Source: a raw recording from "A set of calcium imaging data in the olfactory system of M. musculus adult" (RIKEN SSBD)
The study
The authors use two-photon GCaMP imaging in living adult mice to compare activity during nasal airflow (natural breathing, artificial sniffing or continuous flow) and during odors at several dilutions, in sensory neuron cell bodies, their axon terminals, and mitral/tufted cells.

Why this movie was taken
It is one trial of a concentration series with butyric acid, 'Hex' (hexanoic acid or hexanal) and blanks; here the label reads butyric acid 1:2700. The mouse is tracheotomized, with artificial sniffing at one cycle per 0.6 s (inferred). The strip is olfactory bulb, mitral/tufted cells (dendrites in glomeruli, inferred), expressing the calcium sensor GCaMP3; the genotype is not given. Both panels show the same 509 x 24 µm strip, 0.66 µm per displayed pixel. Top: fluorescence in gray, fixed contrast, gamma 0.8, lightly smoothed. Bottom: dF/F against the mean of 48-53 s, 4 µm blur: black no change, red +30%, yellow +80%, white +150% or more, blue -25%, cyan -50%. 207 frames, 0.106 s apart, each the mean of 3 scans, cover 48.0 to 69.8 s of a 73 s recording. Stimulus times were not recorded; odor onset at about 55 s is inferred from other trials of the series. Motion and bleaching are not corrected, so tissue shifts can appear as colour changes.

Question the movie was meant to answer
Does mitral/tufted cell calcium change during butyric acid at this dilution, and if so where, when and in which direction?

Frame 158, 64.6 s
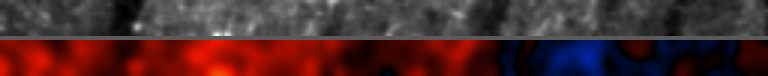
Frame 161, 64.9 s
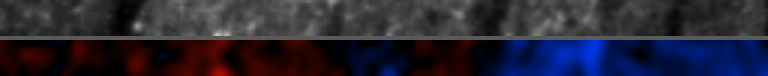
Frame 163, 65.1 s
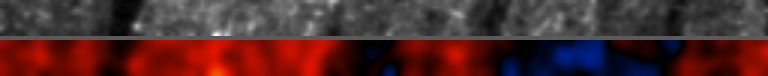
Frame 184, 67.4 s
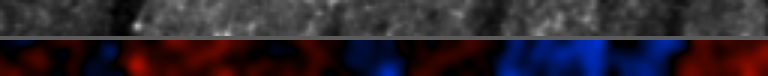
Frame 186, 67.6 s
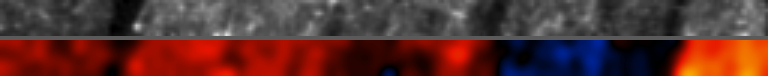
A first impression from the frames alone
The far-end glomerulus seems to run its onset in reverse, from suppressed to increasingly excited by each sniff. Seen: the ripple returns near 62.7 s. Sniff peaks grow from about -12% to 12% (65.1 s), 23%, 30%, 37%, 45% (67.6 s), then level at 51-52%, while troughs rise from about -13% to +15-18%. Growth stops at the last gap. Inference: both a tonic and a phasic component grow, so this is not just larger airflow pulses. One idea explains both ends of the trial: output might depend non-monotonically on concentration, with weak odor exciting and stronger odor silencing, so falling residual odor passes back through the exciting range. Gain change after release from inhibition, or axial drift, remain open. My notes found this absent or much smaller in the blank.

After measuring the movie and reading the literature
Silenced odor glomerulus comes back stronger after weak odor
In 1 of 3 butyric acid trials in one mouse, the one with the weakest dose, a spot in the smell centre that the odor first excites and then silences came back within seconds with sniff responses about three times their earlier size, while after two stronger doses it stayed dark to the end of the clip.

The cause cannot be tested here: there is no odor monitor, repeat or longer recording, and the one check on residual odor came out against its simplest form. The return itself is clear, in 1 of 3 butyric trials in one mouse.

Butyric acid excites the far-end glomerulus at once, then silences it, in 3 of 3 trials. At 1:2700 the sniff ripple is 10.5% before odor and 0.8% during late odor, undetectable against noise. It reappears near 62.7 s and reaches 33-36%; peaks climb from -9 to +52% and troughs from -15 to +18%. The whole territory rises together up to its dark border, with a smaller rise in T2. The gray panel shows the same growth, so baseline division did not make it. A ripple growing 3.2-fold while brightness rises about 1.3-fold is hard to get from a focus change, but T4 and T5 dim, T4 blurs slightly, and depth was not measured.

The blank keeps a 9-13% ripple. After Hex 1:300 there is no rebound (0 of 1 each). At 1:900 and 1:100 the early peak is the same (55-56%), but the mean stays at -14 to -16% to the end. At 1:900 a small ripple returns after 66 s (2.5%, F 16.8); at 1:100 none is detectable then. The order suggests longer silence at higher dose, yet rests on one trial per dose in what looks like a descending series.

Falling residual odor would predict this order, and the recovered response resembles this glomerulus's own Hex response in size. But 'reverse' is not literal. Return takes about 4.7 s against 0.5 s at onset, and it does not retrace the onset path: neighbours T1 and T3 stay near baseline while the far end climbs. At the same neighbour levels after 1:900 the far end is still suppressed. The neighbours may be poor odor gauges, or recovery may depend on history, through sensory-neuron adaptation, block, or release from inhibition. I give residual odor and clean-air release about equal weight.

The ingredients are known. The nearest paper opened reports rebound in suppressed mouse glomeruli and leaves concentration dependence open (PMC13066794). Non-monotonic sensitive glomeruli and biphasic input are also known. What may be new is the sniff-by-sniff growth after silenced airflow responses and a possible dose-dependent delay. The likely source paper was not readable and its Figs 6 and S6 may plot this series. Needed: repeats in random order, a photoionization detector, recordings beyond 60 s after offset, and axon-terminal imaging.

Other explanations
1. Release or rebound in clean air (about 40%). For: history dependence in the T1/T3 comparison; published rebound. Against: nothing decisive; untested.

2. Stronger airflow pulses or general gain (under 5% as sole cause). Against: T4 ripple falls from about 17 to 8-12%, T3 goes only from 7 to 10%. For a small shared part: T1 ripple doubles (7 to 13-15%) and T2 rises (11 to 15-18%) after 1:2700; T1 also rises after 1:900 (10 to 12-15%).

3. Axial drift (about 7%). For: T4 and T5 fall (-11, -6%) as far and T2 rise (correlations -0.82, -0.83, +0.75); T4 sharpness falls to 0.85 and T5 to 0.89, far structure correlation is 0.85. Against: far correlation was already 0.88 during odor; T1-T3 and far sharpness 1.01-1.05; ripple grows 3.2-fold while raw brightness rises about 1.3-fold, so scaling of brightness alone fails. Depth was not measured.

4. Interaction with T4/T5: correlation in 1 trial.

5. Random fluctuation or descending-dose order: not excluded at one trial per dose. Baseline brightness of this territory differs by trial (gray 0.220, 0.195, 0.165, 0.149).

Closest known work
Nearest, PMC13066794 (opened, passages): mouse M/T glomeruli and locust neurons; after-odor responses anticorrelated with odor responses, and rebound excitation after suppression stated. Left as new: the one-trial sniff-by-sniff build-up after a silent airflow response, and possible dependence on dose, which that paper leaves open.

PMC11908152 (opened, passages): sensitive M/T glomeruli with increasing-then-decreasing output; amplitudes during odor, no post-odor recovery in passages read.

PMC8059884 (opened, passages): biphasic excitation-suppression in glutamate input (3.5% of pairs); M/T suppression mirrored in input. Cites Lecoq 2009, Patterson 2013, Matsumoto 2009, which I did not open.

PMC5890244 (opened) and PMC6175855 (opened): single identified glomeruli; no rebound in the passages read.

PMC4672005 (abstract only): adaptation and concentration alter M/T responses similarly.

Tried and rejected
Rejected as causes: in-plane drift, repeated frames, saturation; a uniform change in sniff strength.

Could processing make it? Frames average 3 scans and dF/F uses a 48-53 s baseline and a 4 µm blur. These cannot create a growing 0.6 s ripple confined to one territory; the gray panel, which is not baseline-normalised, shows the same growth (22 to 69% of baseline). The excerpt ends at 69.8 s, so it hides any decay and makes 'silent to the end' a lower bound for 1:900 and 1:100.

Uninformative: sniff phase (period drift shifts all regions).

Measurements against my reading: the T1/T3 state comparison; T1 residual activity is alike after 1:2700 and 1:900 (9 and 8%); T4/T5 fall and T4 blurs slightly; T1's steepest fall is not ordered by dose (60.3 s at 1:100, 62.3 s at 1:900, 61.5 s at 1:2700), so offset timing is uncertain; a weak ripple at 62-65.9 s at 1:100 (0.9%, p 0.008) does not persist; the blank is not inert (T2 -5% at 57-61 s, then +5%). T2 is a partial second case (peaks 10, 34, 65% with falling dose; +15% after 1:2700 only) but also rises 6% after Hex.

